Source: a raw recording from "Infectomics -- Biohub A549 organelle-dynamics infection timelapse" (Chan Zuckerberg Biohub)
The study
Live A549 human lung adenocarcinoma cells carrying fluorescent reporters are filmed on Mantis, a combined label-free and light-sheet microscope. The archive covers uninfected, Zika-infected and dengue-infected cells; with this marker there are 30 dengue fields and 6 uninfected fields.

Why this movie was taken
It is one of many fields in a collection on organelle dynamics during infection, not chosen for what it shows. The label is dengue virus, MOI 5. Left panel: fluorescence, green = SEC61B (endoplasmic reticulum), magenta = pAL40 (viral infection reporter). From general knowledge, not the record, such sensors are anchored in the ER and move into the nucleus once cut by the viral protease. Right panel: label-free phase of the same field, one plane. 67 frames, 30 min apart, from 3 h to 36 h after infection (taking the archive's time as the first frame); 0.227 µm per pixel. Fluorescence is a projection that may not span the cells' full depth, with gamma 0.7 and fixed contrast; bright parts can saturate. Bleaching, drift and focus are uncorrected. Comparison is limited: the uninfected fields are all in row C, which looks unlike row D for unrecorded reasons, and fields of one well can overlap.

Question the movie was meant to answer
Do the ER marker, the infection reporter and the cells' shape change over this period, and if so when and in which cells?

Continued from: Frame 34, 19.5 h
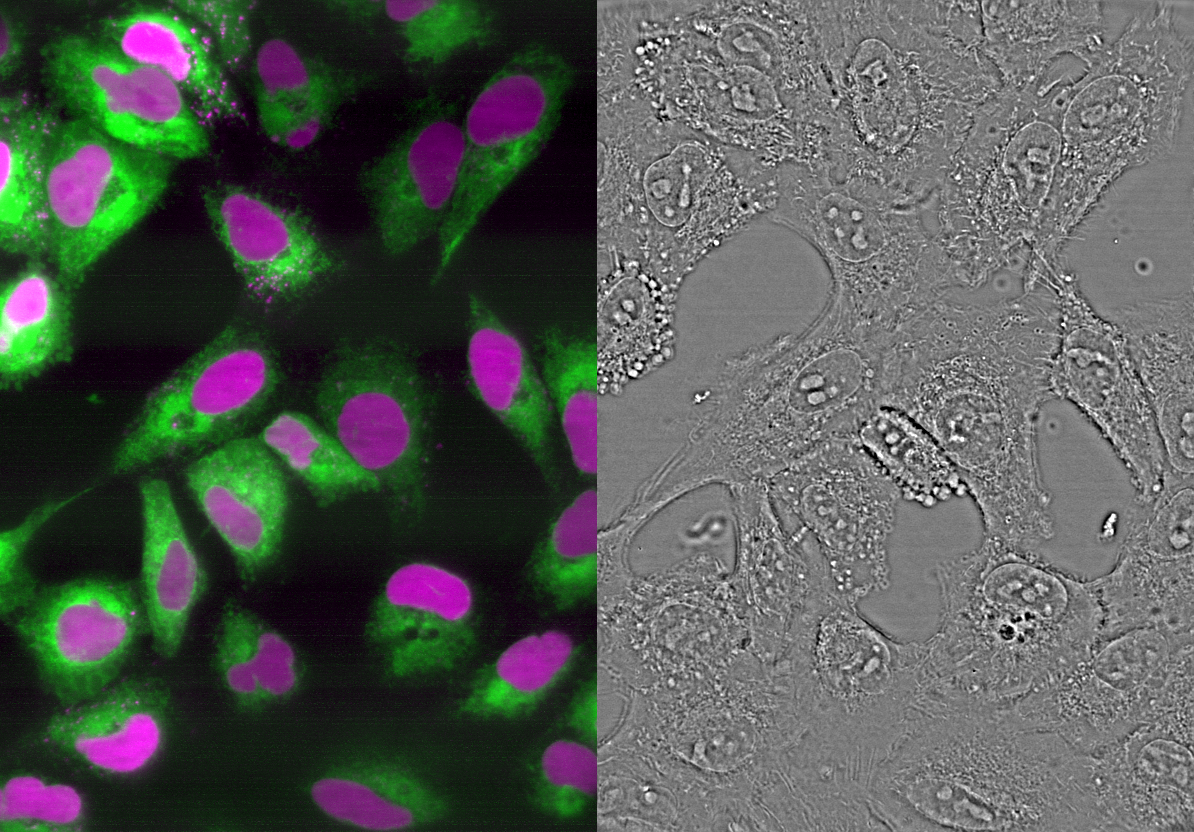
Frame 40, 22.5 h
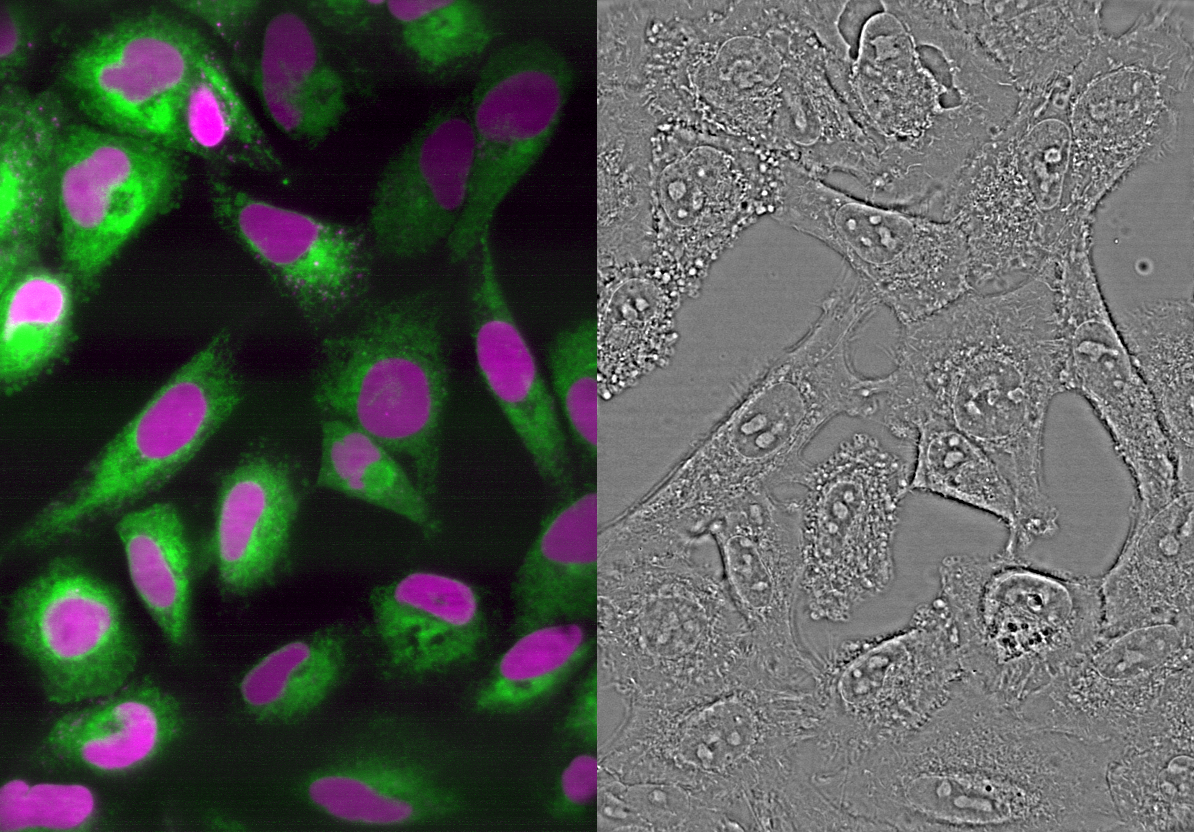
Nuclear reporter now moves in opposite directions in neighbouring cells. The dim-nucleus cell's daughters separate and flatten by 20.5 h, and both nuclei brighten by about a third between 19.5 and 22.5 h while their cytoplasm stays low, so brief re-import is an unlikely cause and cleavage, viral or background, is well supported. Beside them, the right central cell, the earliest to load its nucleus, has fallen to less than half its 14.5 h peak, and the dense-ER cell's nucleus keeps fading. Bleaching alone would not spare the daughters; slowing supply, turnover or leakage are possible.

ER shape is also becoming distinctive. The dense-ER cell loses its blebs and re-spreads as a triangle by 22 h, yet a round SEC61B mass remains pressed into its nucleus. A similar mass indents an upper-left nucleus, and the elongated upper cell's nucleus curves around another, supporting deformation over fragmentation. Flaviviruses concentrate ER beside the nucleus in other cells (PMC10754076), so this may be infection-driven remodelling, though crowded centrosomal ER could look alike.

The elongated upper cell also pulls its edge back around 21 h, opening a gap from its neighbours that has partly closed by 22.5 h. One strongly reporter-positive upper-left nucleus compacts as its cell squeezes past a neighbour, which could concentrate its signal. The phase-dark vacuoles enlarge, exclude ER through 21.5 h, then break into smaller ones.

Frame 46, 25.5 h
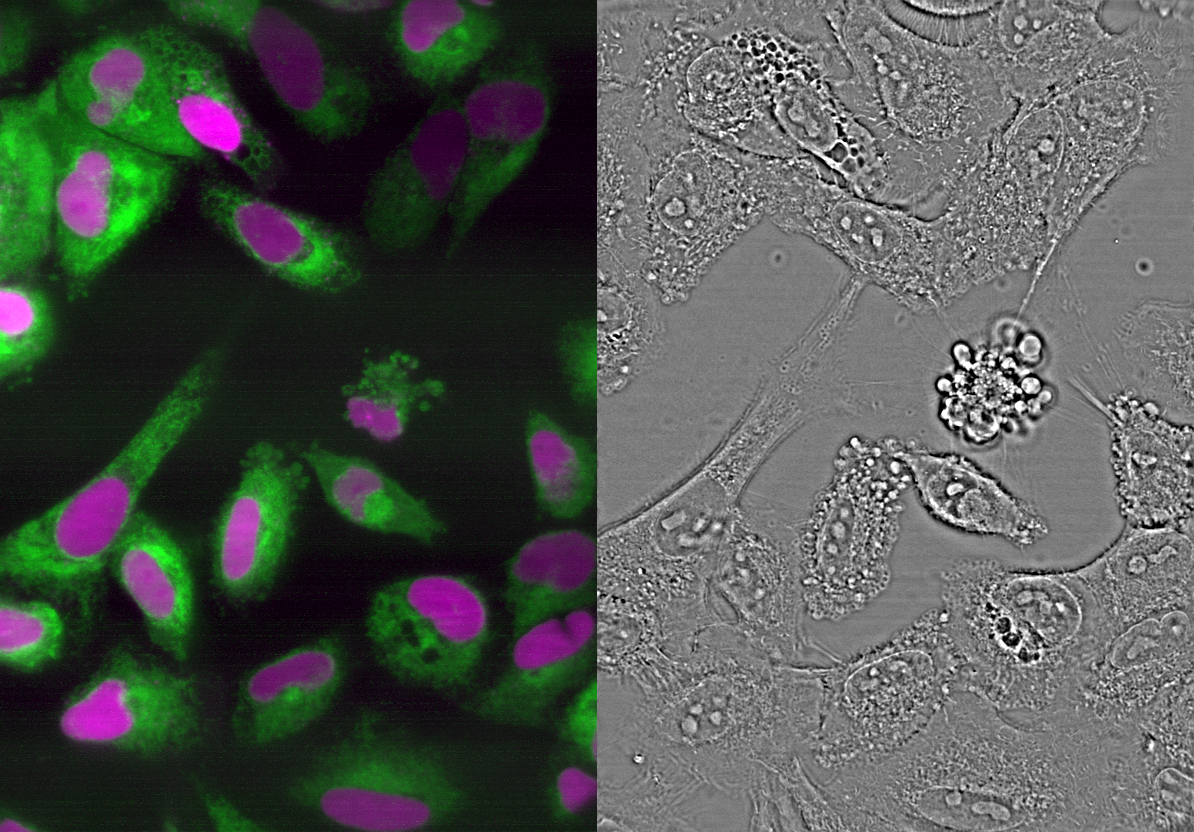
The right central cell, the first of the central group to load its nucleus with reporter, collapses, probably by apoptosis. Its nuclear reporter peaked near 14.5 h and has held at under half that level since about 20 h. At 25 h it is still spread with an oval nucleus; by 25.5 h it is a small ball covered in SEC61B-containing blebs, attached by thin fibres. Its reporter is held in a shrunken, irregular mass rather than dispersed as in earlier mitoses, so nuclear condensation fits better than division. Early protease activity followed about 18 h later by death is what a lytic infection might look like, but brighter nuclei survive nearby, so reporter level at this moment does not predict death.

The upper-left cell with the compact, very bright nucleus fills with phase-dark vacuoles from about 24.5 h, which exclude ER on both sides of the nucleus by 25.5 h. Flaviviruses are known to cause vacuolation, but the lower vacuolated cell survives with its vacuoles partly reduced.

The dense-ER cell narrows as its neighbour collapses, yet its round SEC61B mass stays pressed into the nucleus, favouring a stable structure over transient crowding. The right-hand spindle contracts and blebs after 24.5 h with its nucleus intact.

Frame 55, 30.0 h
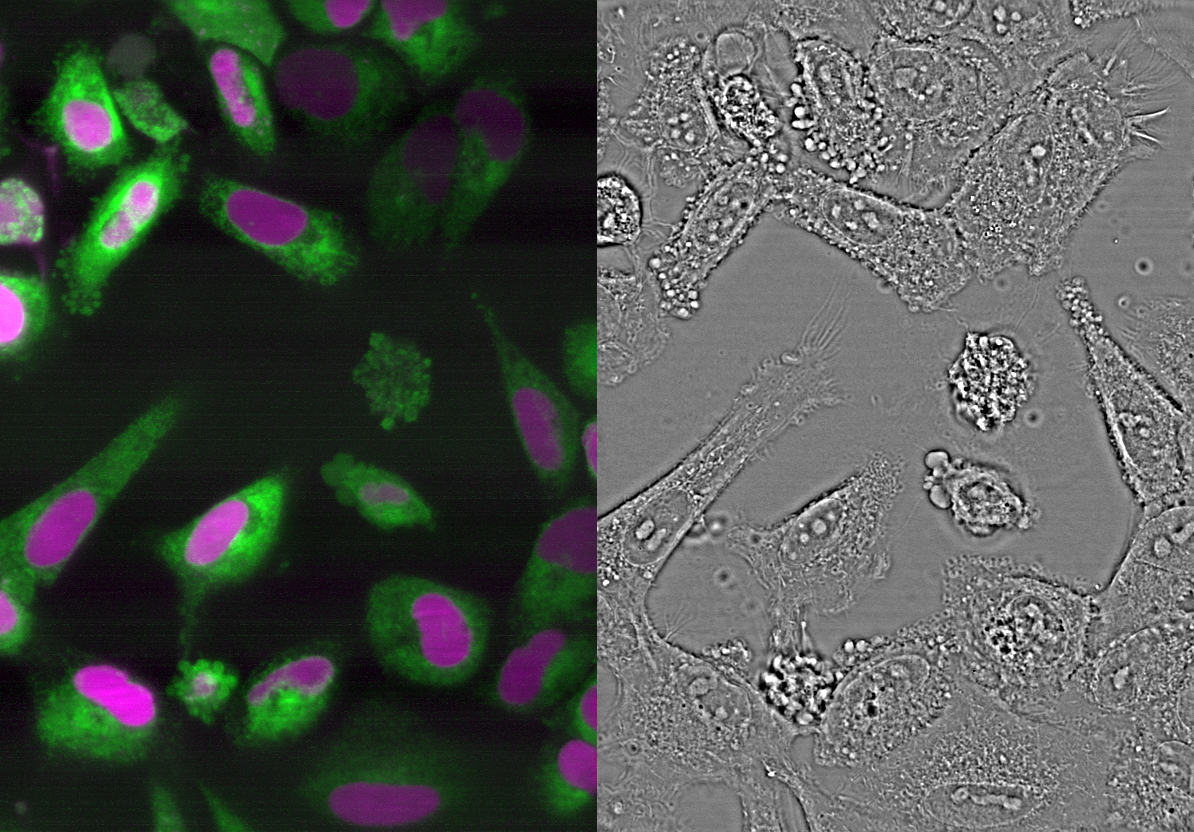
Cell death is spreading, and dying cells lose reporter while retaining ER membrane. The right central cell's corpse keeps only a remnant of reporter by 26 h and none by 27 h, as clear balloons swell from it, yet SEC61B persists in its blebs. Late apoptotic membrane rupture probably released a soluble pool, so low reporter in a corpse says little about earlier protease activity.

The upper-left cell with an ER-indented nucleus divides: it rounds up by 27 h with layered SEC61B and dispersed reporter, and by 27.5 h two daughters with small reporter-filled nuclei replace it, so dense ER did not block division. Its upper neighbour, with dense ER in the cleft of its lobed nucleus since about 13 h, collapses by 27.5 h into a reporter-poor, ballooning body. A left-edge cell becomes a blebbing ball. Between 29.5 and 30 h one of the dim-nucleus cell's daughters collapses, its nuclear reporter still high just before.

The contracted dense-ER cell shrivels, its nuclear reporter still falling, and its round mass is no longer distinct, weakening my claim of a stable structure. Both vacuolated cells survive as their vacuoles shrink, although the upper one narrows, blebs and loses about half its nuclear reporter. Infection may link these deaths, but that remains unproven.

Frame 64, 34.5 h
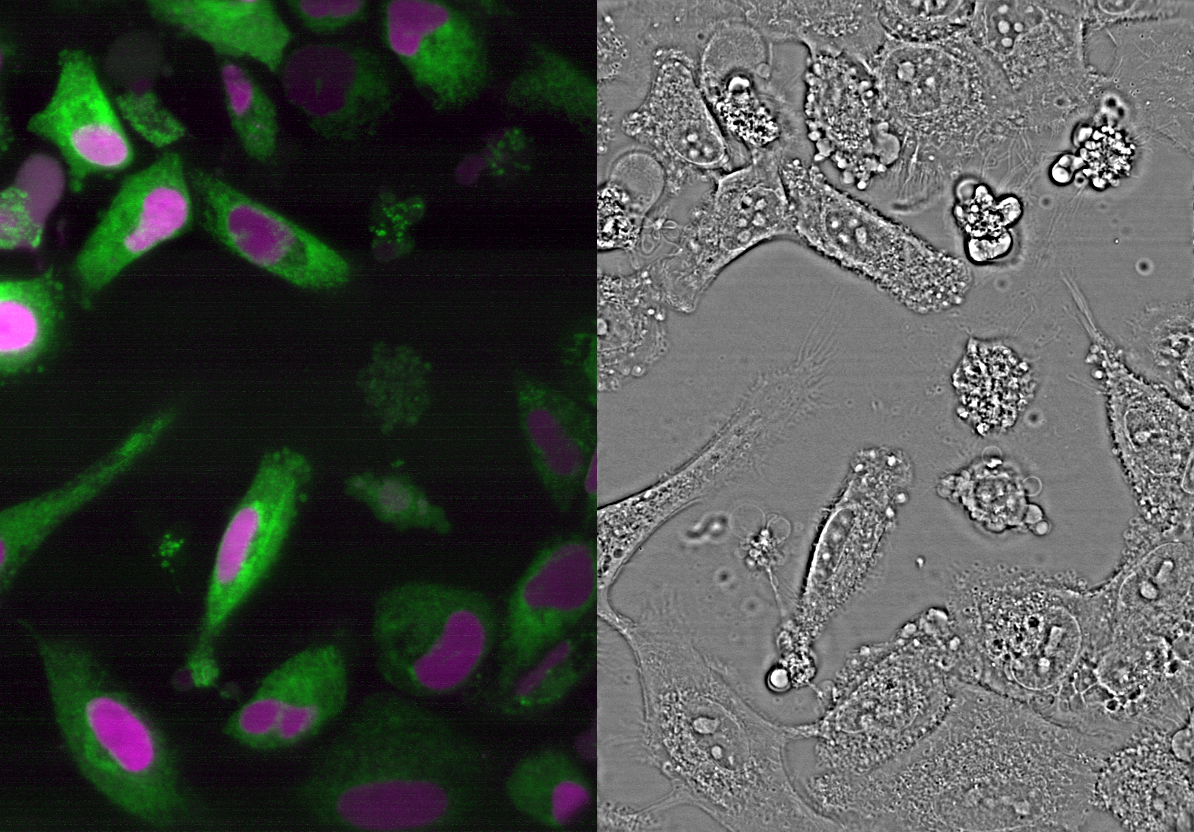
Death continues, and the corpses show how the two markers part company. The collapsed daughter of the dim-nucleus cell breaks into two bodies joined by a strand by 31 h, as in apoptotic fragmentation. Its upper piece is reduced to SEC61B specks by 33 h, while its lower piece swells pale balloons. At the left edge, a corpse's balloon fills with reporter but little SEC61B, suggesting that soluble reporter can leak into blisters separated from ER membrane. This refines my 30 h account: some reporter is displaced into balloons before it is lost.

In the upper right, two flat cells with dim nuclear reporter collapse in turn, one by 30.5 h and the other between 33.5 and 34 h. Their nuclei were not always dim: they held about three to four times as much reporter at 17–20 h and faded over the hours before death. Fading also occurs in cells that survive, and one cell died with a bright nucleus, so neither level nor loss reliably predicts death.

One lower cell's nucleus reshapes around dense ER and becomes two touching lobes by 34 h without the cell rounding, so deep folding is likelier than mitosis. The upper vacuolated cell's nucleus shrinks further as large blebs persist, and a lower-right neighbour now shows vacuoles too. Infection remains a plausible but unproven cause.

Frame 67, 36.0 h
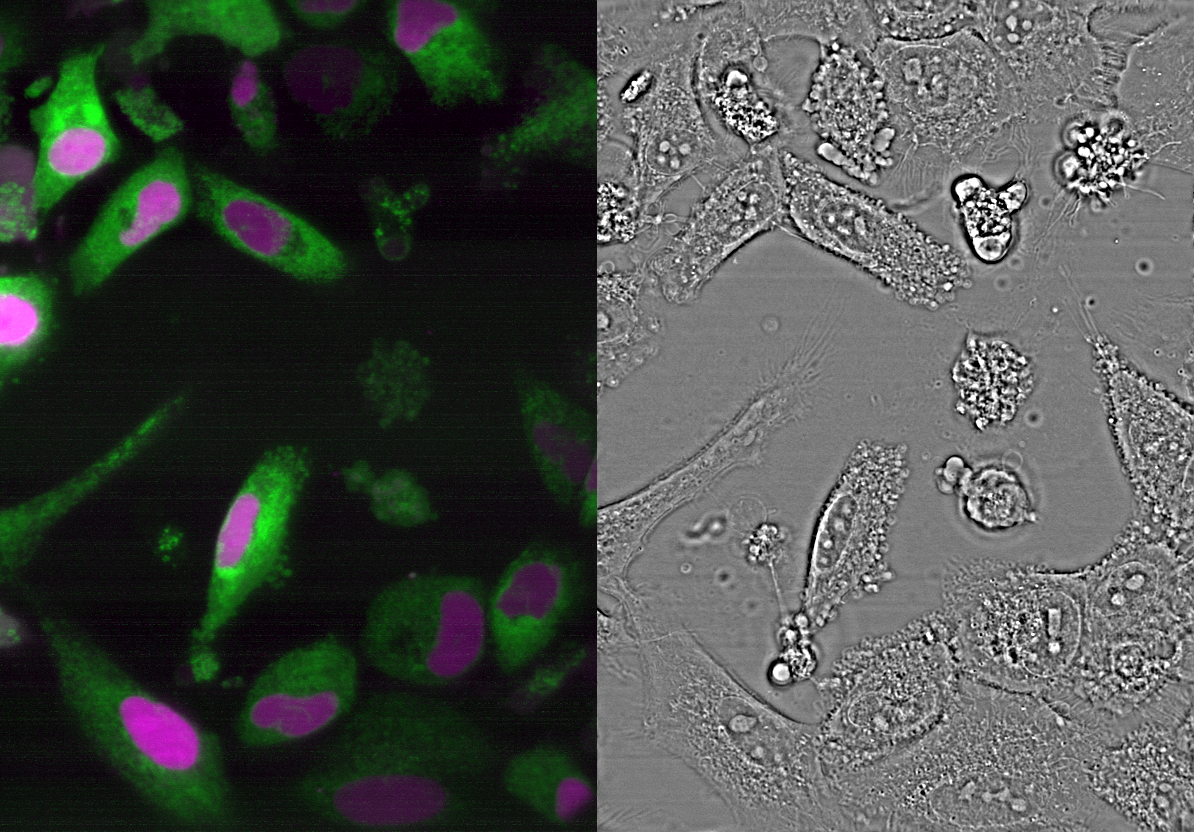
The newly vacuolated lower-right cell has probably died by membrane rupture. Its elongated nucleus, already narrowing and dimming, still holds reporter at 34.5 h but has lost it by 35 h, leaving only faint SEC61B wisps and a grainy body in phase without marked rounding. Loss this fast fits escape of a soluble pool. The shrivelled dense-ER cell takes a slower route: its nuclear reporter, fading for many hours, is no longer distinct by 35.5 h as the cell becomes a round, ballooning body that keeps diffuse SEC61B. The left-edge and upper-right corpses' balloons also fade, supporting displacement into blisters followed by loss.

The lower cell's two nuclear lobes rejoin into one bean-shaped nucleus crossed by a SEC61B line, confirming a deep envelope fold rather than division. The bottom central spindle cell, the dim-nucleus cell's surviving daughter, blebs along its free flank while its tail stays anchored, and its nucleus becomes indented by ER yet keeps its reporter.

By 36 h, then, nuclear reporter persists in most survivors, ER-associated nuclear deformation is common, and deaths cluster after 25 h. The cell-by-cell rise of nuclear reporter makes viral cleavage the likeliest cause of the signal, but infection was not stained and no matched uninfected field exists, so it is unproven, as is the cause of the deaths.

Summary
A549 cells carry SEC61B in an ER network continuous with the nuclear envelope, where dengue is known to translate and replicate. At 3 h the reporter lies mainly in cytoplasm and puncta. From about 7 h it leaves the cytoplasm and fills nuclei, cell by cell: by 10.5 h several nuclei are 4–7 times as bright as their cytoplasm, by 13.5 h most are positive, and by 19.5 h nearly all are, with few puncta left.

Meanwhile cells bleb, spread and migrate reversibly, and several divide between 3 and 27.5 h. Mitosis disperses the nuclear reporter and daughter nuclei reconcentrate it, so much of it is soluble and import-competent. From about 12.5–13.5 h, and more widely by 22.5 h, dense ER indents some nuclei. From 25.5 h cells collapse into blebbing or ballooning corpses, which lose reporter but often retain SEC61B. By 36 h the layer is sparser and most survivors remain nuclear-positive, many dimmer than at their peak.

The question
Largely answered for the reporter. The right central cell's nuclear-to-cytoplasmic ratio rises from about 0.6 at 3 h to 1.5 at 7 h, 3.9 at 9.5 h and 13 at 13.5 h. The dim-nucleus cell stays near 1 until 16 h, then reaches 3 by 18 h, before dividing. Another dengue field (well D4) rises over similar hours, whereas the uninfected fields examined, a dengue-labelled row C field and well D2, whose label is doubtful, keep dark nuclei to 36 h. A similar reporter in dengue-infected U2OS cells entered nuclei from about 8 h and not in mock cells (PMC9640912). Viral cleavage is therefore likely, though without a matched control or staining it is not proven.

SEC61B mostly follows cell shape, with dense juxtanuclear ER in a subset. Blebbing is present from 3 h, and blebs, vacuoles and lobed nuclei also occur in reporter-dark D2 cells, so they are not specific infection signs. Deaths are clear, including the right central cell at 25.5 h and upper-right cells at 30.5 and 34 h; their cause is not.

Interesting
1. Reporter-positive cells still divide (13–13.5, 16–17 and 27–27.5 h), so the processing seen here does not immediately block the cycle. I am confident of the divisions, less of infection. Pairing the reporter with a cell-cycle sensor, and staining NS3 or double-stranded RNA afterwards, would test this.

2. Dense ER presses into or folds across nuclei, and lobes can rejoin (34–36 h). Flaviviruses concentrate ER in perinuclear replication compartments (PMC10754076), but centrosomal ER and contractility could look alike. The deformation is well supported, its cause uncertain. Volumetric imaging with lamin, centrosome and NS4B labels, then electron microscopy, could separate these.

3. Nuclear reporter peaks and then fades in many cells. The right central cell, first of its group to load, lost over half its signal by 20 h and died at 25.5 h; the upper-right cells faded before dying too. Yet some faded cells survive, and one daughter of the dim-nucleus cell died bright, so neither level nor fading predicts death. Bleaching may contribute, but that cell's surviving daughter brightened over the same hours. Reporter turnover, falling expression or nuclear leakage, perhaps after viral damage to nuclear pores, are alternatives. Confidence is moderate, given few cells. Caspase and membrane-integrity dyes, a protease-inhibited control and unilluminated wells would help.

